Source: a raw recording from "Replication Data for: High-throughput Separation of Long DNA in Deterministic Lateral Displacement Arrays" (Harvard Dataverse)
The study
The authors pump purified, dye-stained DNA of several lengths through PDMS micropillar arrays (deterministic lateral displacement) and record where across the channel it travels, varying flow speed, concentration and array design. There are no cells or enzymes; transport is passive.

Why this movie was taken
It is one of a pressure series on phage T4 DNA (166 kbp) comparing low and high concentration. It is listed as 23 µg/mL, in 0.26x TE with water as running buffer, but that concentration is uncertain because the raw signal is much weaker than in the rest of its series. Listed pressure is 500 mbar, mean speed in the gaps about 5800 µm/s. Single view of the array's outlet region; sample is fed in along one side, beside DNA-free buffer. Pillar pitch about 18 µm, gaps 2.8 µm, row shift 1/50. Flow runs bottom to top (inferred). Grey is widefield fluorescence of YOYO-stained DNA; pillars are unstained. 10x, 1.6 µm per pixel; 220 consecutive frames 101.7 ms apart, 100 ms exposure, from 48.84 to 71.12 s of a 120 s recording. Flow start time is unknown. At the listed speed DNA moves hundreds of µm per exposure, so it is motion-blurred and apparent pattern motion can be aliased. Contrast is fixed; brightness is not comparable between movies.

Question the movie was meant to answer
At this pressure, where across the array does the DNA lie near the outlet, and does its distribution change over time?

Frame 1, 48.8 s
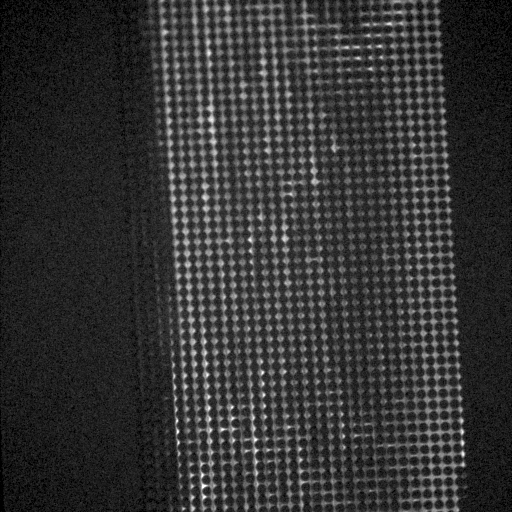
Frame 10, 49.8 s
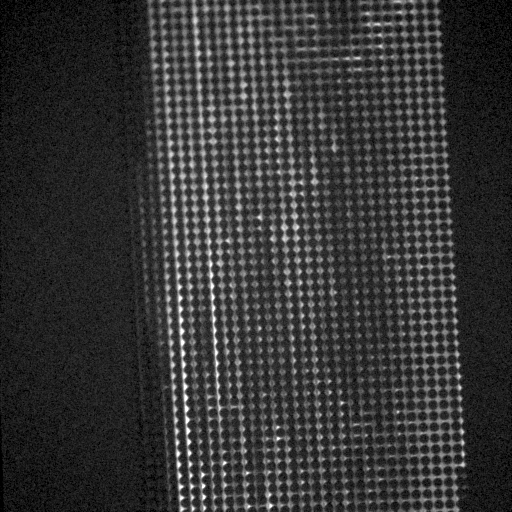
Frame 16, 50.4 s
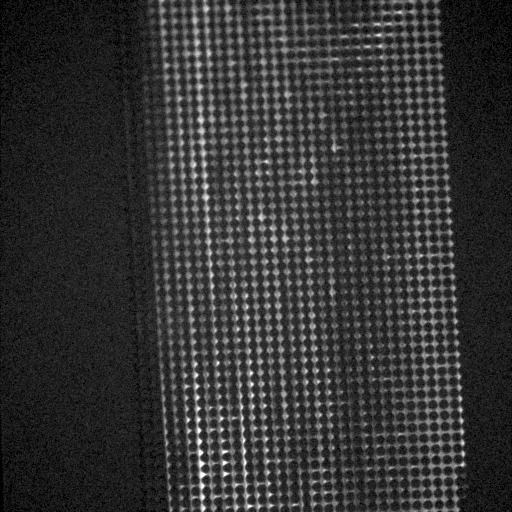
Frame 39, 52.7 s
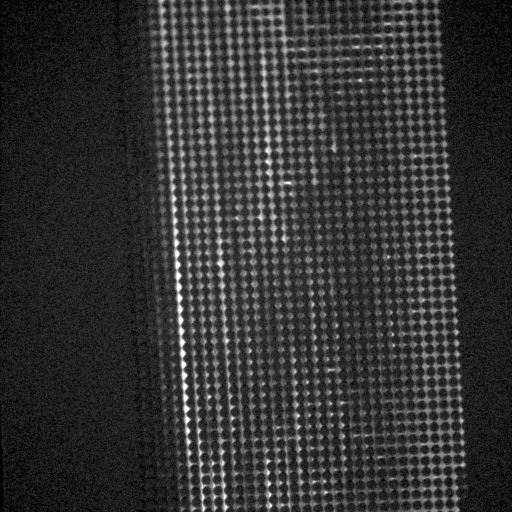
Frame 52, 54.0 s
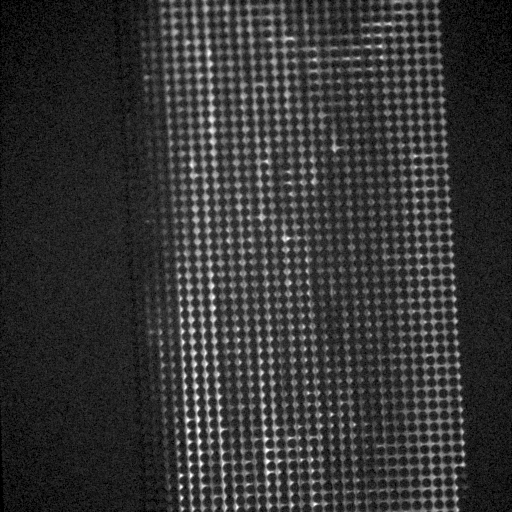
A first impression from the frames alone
A quiet and a noisy DNA population flow side by side, possibly sorted by length. Seen: DNA has two maxima across the array. The wall-side one is even and steady, the buffer-side one fluctuates strongly, and a lastingly poorer strip lies between them. Known: in displacement arrays small objects weave and stay near the feed side, while large ones are bumped away, and long DNA can break in strong flow. Inference: the wall side may carry shorter or sheared fragments that weave, and the buffer side may carry intact T4 that is bumped and interacts. That would explain position and noise together. Alternatives are DNA held back by a wall effect, or a strip depleted by an obstacle upstream.

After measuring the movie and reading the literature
Steady undisplaced DNA beside a flickering displaced stream
In one recording of a DNA-sorting pillar array, DNA that stayed on the feed side flows steadily while DNA pushed across the channel flickers strongly; this fits the paper's remark that its T4 sample contained many shorter pieces, but DNA length was not and cannot be measured in the movie.

What is not tested comes first: nothing here measures DNA length, lane speed or the inlet profile, and the full pattern appears in one recording of five.

In that recording it is real. DNA spans nearly the whole array near the outlet: a broad displaced stream peaking close to the far wall, a dimmer strip at lane 21, and a second maximum against the feed wall. The strip was dimmer than both sides in 220 of 220 frames, kept its lane, and was already present where flow enters the view. Lane fluctuation was about 20% in the displaced stream, 14% in the strip and 5% on the feed side. Photon noise cannot give this order, as the feed side is brighter than the strip but varies less in absolute terms. The difference survives without undoing the display gamma and in both halves of the excerpt. Much of the remaining feed-side variation is common light.

In the other four movies lane fluctuation is also lower on the feed side (4 of 4), but the separating dip is shallow (6-12% against 50%), is in every frame in only one, and block fluctuation goes the other way in two, where common light contributes strongly.

The feed side is the undisplaced side: dilute T4 lies nearer to it at 1000 mbar than at 50 mbar. The source paper states that its T4 sample contained a considerable portion of shorter fragments, gone after re-running the deflected fraction, that 5 kbp DNA is never displaced, and that displaced concentrated T4 becomes unstable at millimetres per second. Together these would predict what is seen, with fragments pre-existing rather than made in the array. This is inference, about 60% likely.

Several measurements speak against it or fail to support it. Independent intact T4 would by my estimate fluctuate by only 1-4%, so quietness does not mean short; the noisy side is what needs a collective cause, in line with streaks correlated over roughly 100 pixels in nearly independent lanes. The feed-side share is 26% here but 9% at 50 mbar at the same listed concentration, which suits undisplaced intact T4 as well as fragments. DNA fills the spaces between pillars more on the feed side in both concentrated movies, but dilute T4 at 1000 mbar fills them equally, and these spaces flicker.

The nearest paper opened is the source itself. Later work by the group describes lasting depletion patterns in other arrays (PMC10893274). What remains new is modest: a steady stream beside an unsteady one in a single recording of uncertain concentration. Sizing both outlet fractions would decide.

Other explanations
1. Intact T4 left undisplaced near the feed wall because it is stretched or dilute (about 25%). For: the larger feed-side share at 500 than at 50 mbar; dilute T4 at 1000 mbar lies mostly in the feed half and fills spaces as much; flickering spaces could be trapped long molecules. Against: a small separate feed-side signal also at 50 mbar, where T4 displaces well.
2. The instability carving a depleted strip or splitting one T4 stream (about 10%). For: lasting depletion patterns in hexagonal and disordered arrays (PMC10893274); an additional peak for semidilute lambda DNA at 8.4 and 17 mm/s. Against: a shallow minimum at 50 mbar, where the paper calls streams of this concentration stable (53 and 630 um/s).
3. Upstream obstacle or clog (about 3%). For: trapped bright spots lie along the left edge of the strip in the upper half. Against: strip already at the upstream edge of view, same lane throughout; a clog farther upstream is not testable.
4. Adsorbed DNA or haze (about 2%). Against: +0.6% trend in 22 s of continuous light, DNA fills gaps rather than outlining pillars. For: most remaining feed-side variation follows common light (r=0.92).
A further contributor, not testable: more motion averaging in faster feed-side lanes.

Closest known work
Nearest: PMC9611613 (opened, source paper). Same device and DNA; reports shorter fragments in T4, undisplaced 5 kbp DNA and instability of the displaced concentrated stream. Left as new: only the within-recording comparison of steadiness and the lasting strip, in one movie.
PMC10893274 (opened in passages): DNA waves and lasting depletion zones in hexagonal and disordered arrays, no lasting average pattern in quadratic ones; no length sorting in the passages read.
PMC10603618 (opened in passages): DNA waves in pillar arrays, DNA-depleted dead zones, symmetry control; notes waves both increased and decreased DLD separation; no short/long steadiness comparison in the passages read.
PMC5430809 (not opened, search opening only): elastic turbulence in entangled DNA in a rheometer; no array.
PMC6412290 (not opened, search opening only): elastic turbulence in multi-stream polymer flow; no DNA sorting.

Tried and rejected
Clog inside the view: rejected. Photon noise: rejected. Drift, splices, clipping, display gamma, choice of excerpt half: rejected. Static adsorbed DNA: unlikely. Low CV as proof of short DNA: rejected (depth assumed). Dead-zone filling as a length marker: same pattern in 2 of 2 movies listed at 23 ug/mL, contradicted by dilute T4 at 1000 mbar, unreadable in the other 2 dilute movies because pillar shading gives negative ratios. Repeat of the full pattern elsewhere: 0 of 4. Buffer-side stream lying beside broad DNA-free buffer: not so here, DNA reaches within about 3-4 lanes of the opposite wall.

